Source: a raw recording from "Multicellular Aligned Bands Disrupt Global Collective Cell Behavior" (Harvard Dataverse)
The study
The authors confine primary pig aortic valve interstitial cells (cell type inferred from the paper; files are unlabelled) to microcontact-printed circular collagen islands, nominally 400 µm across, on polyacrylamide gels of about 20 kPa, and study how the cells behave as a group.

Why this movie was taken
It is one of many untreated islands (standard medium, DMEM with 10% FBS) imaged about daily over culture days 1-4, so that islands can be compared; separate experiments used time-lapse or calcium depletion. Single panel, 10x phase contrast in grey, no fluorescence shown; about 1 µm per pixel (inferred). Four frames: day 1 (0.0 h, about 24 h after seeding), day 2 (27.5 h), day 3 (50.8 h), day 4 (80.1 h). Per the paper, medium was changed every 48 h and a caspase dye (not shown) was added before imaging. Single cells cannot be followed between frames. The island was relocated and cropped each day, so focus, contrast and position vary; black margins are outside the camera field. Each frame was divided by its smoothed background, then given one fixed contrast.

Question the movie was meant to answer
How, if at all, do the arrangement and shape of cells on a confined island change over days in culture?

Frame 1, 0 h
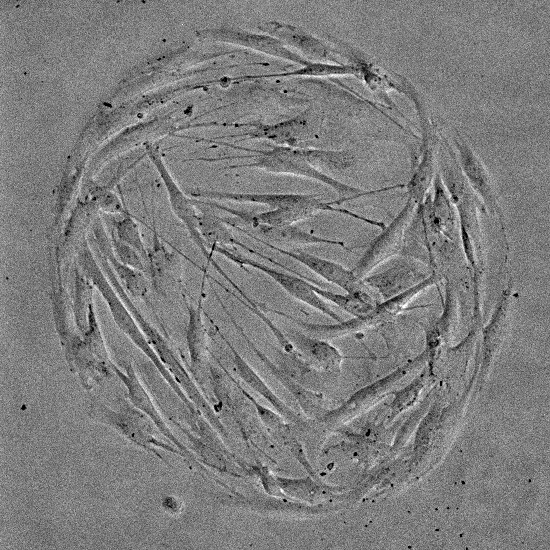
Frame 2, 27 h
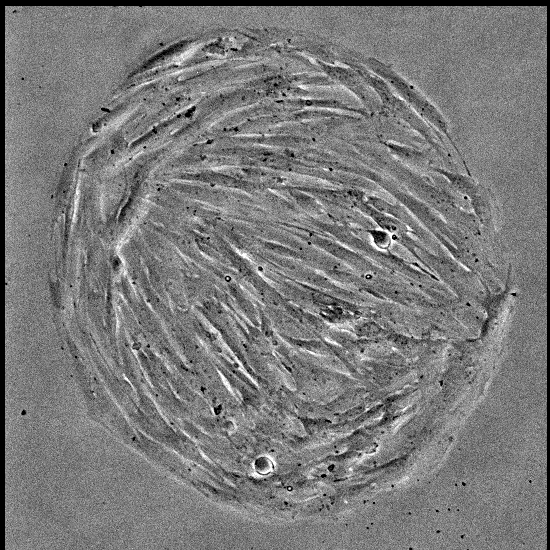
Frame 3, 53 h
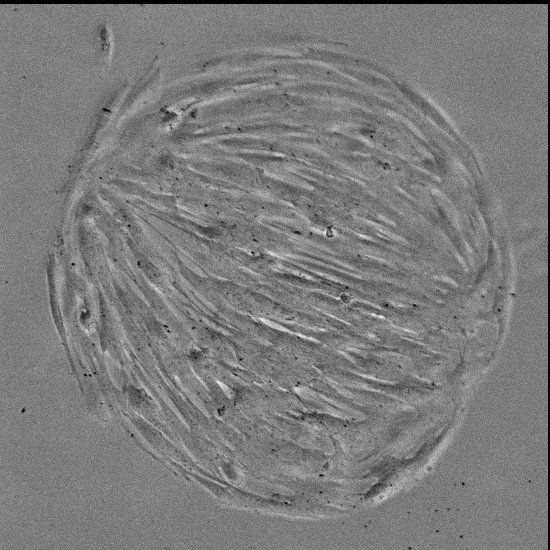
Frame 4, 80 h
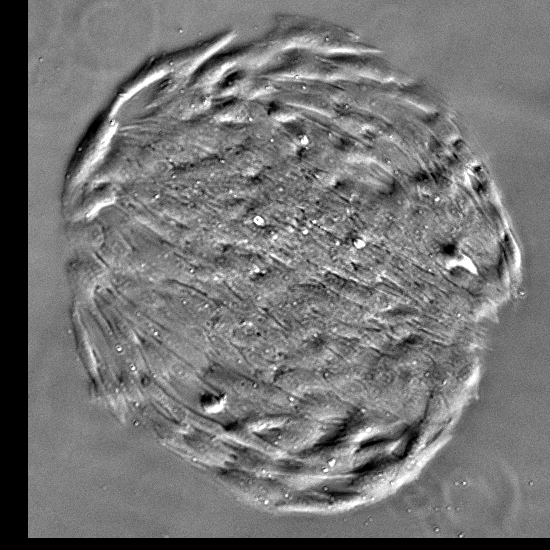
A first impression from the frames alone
The stream ends sit almost on the rim, farther out than the simple two-defect pattern predicts. Frames: at 53 h the left focus lies by eye at about 0.85-0.9 of the island radius and the right end at about the same or farther out. At both, interior cells meet the border nearly end-on. Knowledge: for a passive nematic with strong tangential edge alignment, two +1/2 defects are expected at roughly two thirds of the radius. Inference: the edge may fail to hold cells tangential at two places, so the defects are nearly expelled and the interior relaxes to parallel streams. Strong cell-cell alignment, contractile cells or slow outward drift could produce this. It would make the island a measure of alignment at the edge against alignment among neighbours.

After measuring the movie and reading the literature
Two alignment faults near the island's edge
On one of four circular islands of valve cells, both points where the central stream of cells meets the ring of edge cells lay on day 3 nearer the edge than the simplest liquid-crystal model predicts, although the edge cells still ran along the rim; the cause is untested.

First, what speaks against the claim. Only 1 of 4 islands has two clean faults both beyond 0.8 of the radius on day 3. In this movie one of the four stream ends, the left at 27 h, lies at 0.60. The cause could not be tested by perturbation, and the one direct test of my preferred cause was mixed.

Valve interstitial cells on a printed disc line up with the rim and with one another. A disc cannot satisfy both everywhere, so two half-integer faults form. The simplest theory, with equal splay and bend constants and a tangential rim, puts them at 0.669 of the radius (PMC8767198).

Seen: at 53 h the left fault is at 0.90 and the right at 0.83-0.88; a whole-field fit gives 0.92 and 0.88 and fits better than faults at 0.669 (0.074 against 0.127). Planted faults were recovered within about 0.04. At fine smoothing the right end is diffuse. At 27 h the right end is at about 0.85, so the first reader's observation holds at 53 h and half holds at 27 h.

Seen: the rim does not lose its order here. In the ring 0.88-0.96, no sector of 36 exceeds 45 degrees from tangent at either time, though one near the right end reaches about 37. This contradicts the proposed edge failure on this island. It may apply to two others: on day 3, 3 and 10 of 36 sectors are non-tangential in 15-1 and 17-2, the latter in a dim frame.

Inferred: a tangential rim with faults far out is what a nematic with costly bend would do. A relaxed model gives 0.68, 0.79 and 0.85 for bend/splay ratios of 1, 2 and 3, so 0.90 needs more than 3. The measured splay/bend ratio changes sign of agreement with smoothing at 53 h. Slow relaxation from the initial layout is nearly as likely, since the left end moved from 0.60 to 0.90 in a day while the right stayed.

An outward trend over days is not shown: the left end first moved inward (0.74 to 0.60), 6-2 does not fit, and 17-2 shows two faults again on day 4.

Processing cannot turn cell axes, but circles were set partly by eye and focus varies. The source paper could not be opened; its title suggests that it describes the aligned band. What remains is one island departing quantitatively from a known pattern.

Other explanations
1. History and slow relaxation, about 30%: the ends stay where rim layer and domains happened to meet. For: left end 0.60 at 27 h and 0.90 at 53 h; 0.60 and 0.85 in one frame; wide scatter among islands; the gap to the rim is only about 23-40 px. In an approximate equal-constants calculation, placing both at 0.88 costs only about 0.65 K. Against: both ends and an independent fit agree at 53 h. No test separates this from the preferred reading with one frame a day.

2. Weak edge anchoring (first reader), about 20%. For: in a disc model faults move from 0.66 to 0.74 and then leave as anchoring falls; non-tangential rim arcs occur on day 3 in 15-1 (3 of 36 sectors) and 17-2 (10 of 36, dim frame). Against: 0 of 36 such sectors in the main movie at 27 and 53 h. The anchoring that would give 0.85-0.9 was not resolved (WR/K between 12 and 4).

3. Active stress or drift, about 10%. For: the left end moved out. Against: the right end did not (0.85 to 0.85); no velocities; in standard theory contractile stress would push such a fault inward (recalled, not tested).

4. Outline, smoothing or focus, about 5%. Against: checks. For: circles were placed partly by eye and the right end splits at fine smoothing.

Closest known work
Nearest paper opened: PMC8767198 (passages read). It computes two +1/2 faults in a disc with tangential edge, recovers the minimum at 0.669, and says Duclos et al. 2017 found only two +1/2 faults in spindle-cell discs at positions consistent with that prediction. Same: geometry, edge orientation, two faults. Different: no cell data of its own, and equal elastic constants in the passages read. Left as new: one valve-cell island with both faults at 0.83-0.92 and a tangential rim.

Duclos et al. 2017, Nat Phys: not opened, known only through PMC8767198.

PMC8478414 (passages opened): rat embryonic fibroblasts on discs go from circumferential to radial at the boundary by 48 h, while 3T3 cells stay circumferential. Different: here the rim stays tangential on the main island.

PMC5789434 (passages opened): nematic theory, faults gather near a circular wall under strong anchoring, leaving a near-uniform centre. Similar pattern, no cells.

PMC7220327, PMC8220479: tried, could not be opened. PMC10372565: passages opened, fibroblasts on ridged patterns, not this question.

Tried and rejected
Pipeline bias: planted faults recovered, so rejected as the main cause. Failing rim on the main island: not found at 27 or 53 h. Approximate K3/K1 calculation: superseded by the relaxed model, which needs a larger ratio. Splay/bend ratio as proof of anisotropy: inconclusive. Outward trend over days: not established, see novel_case. Day-1 and day-4 frames of the main movie: too sparse or unstable to carry the claim. One last literature search was refused, so the search for nearby papers is incomplete.

Artefact from processing: the frames are background-divided, cropped and given one fixed contrast; these do not rotate cell orientations inside the island, but focus differs between days and could alter which layer is seen. Four daily snapshots were chosen by the authors, so movement between days is not followed.

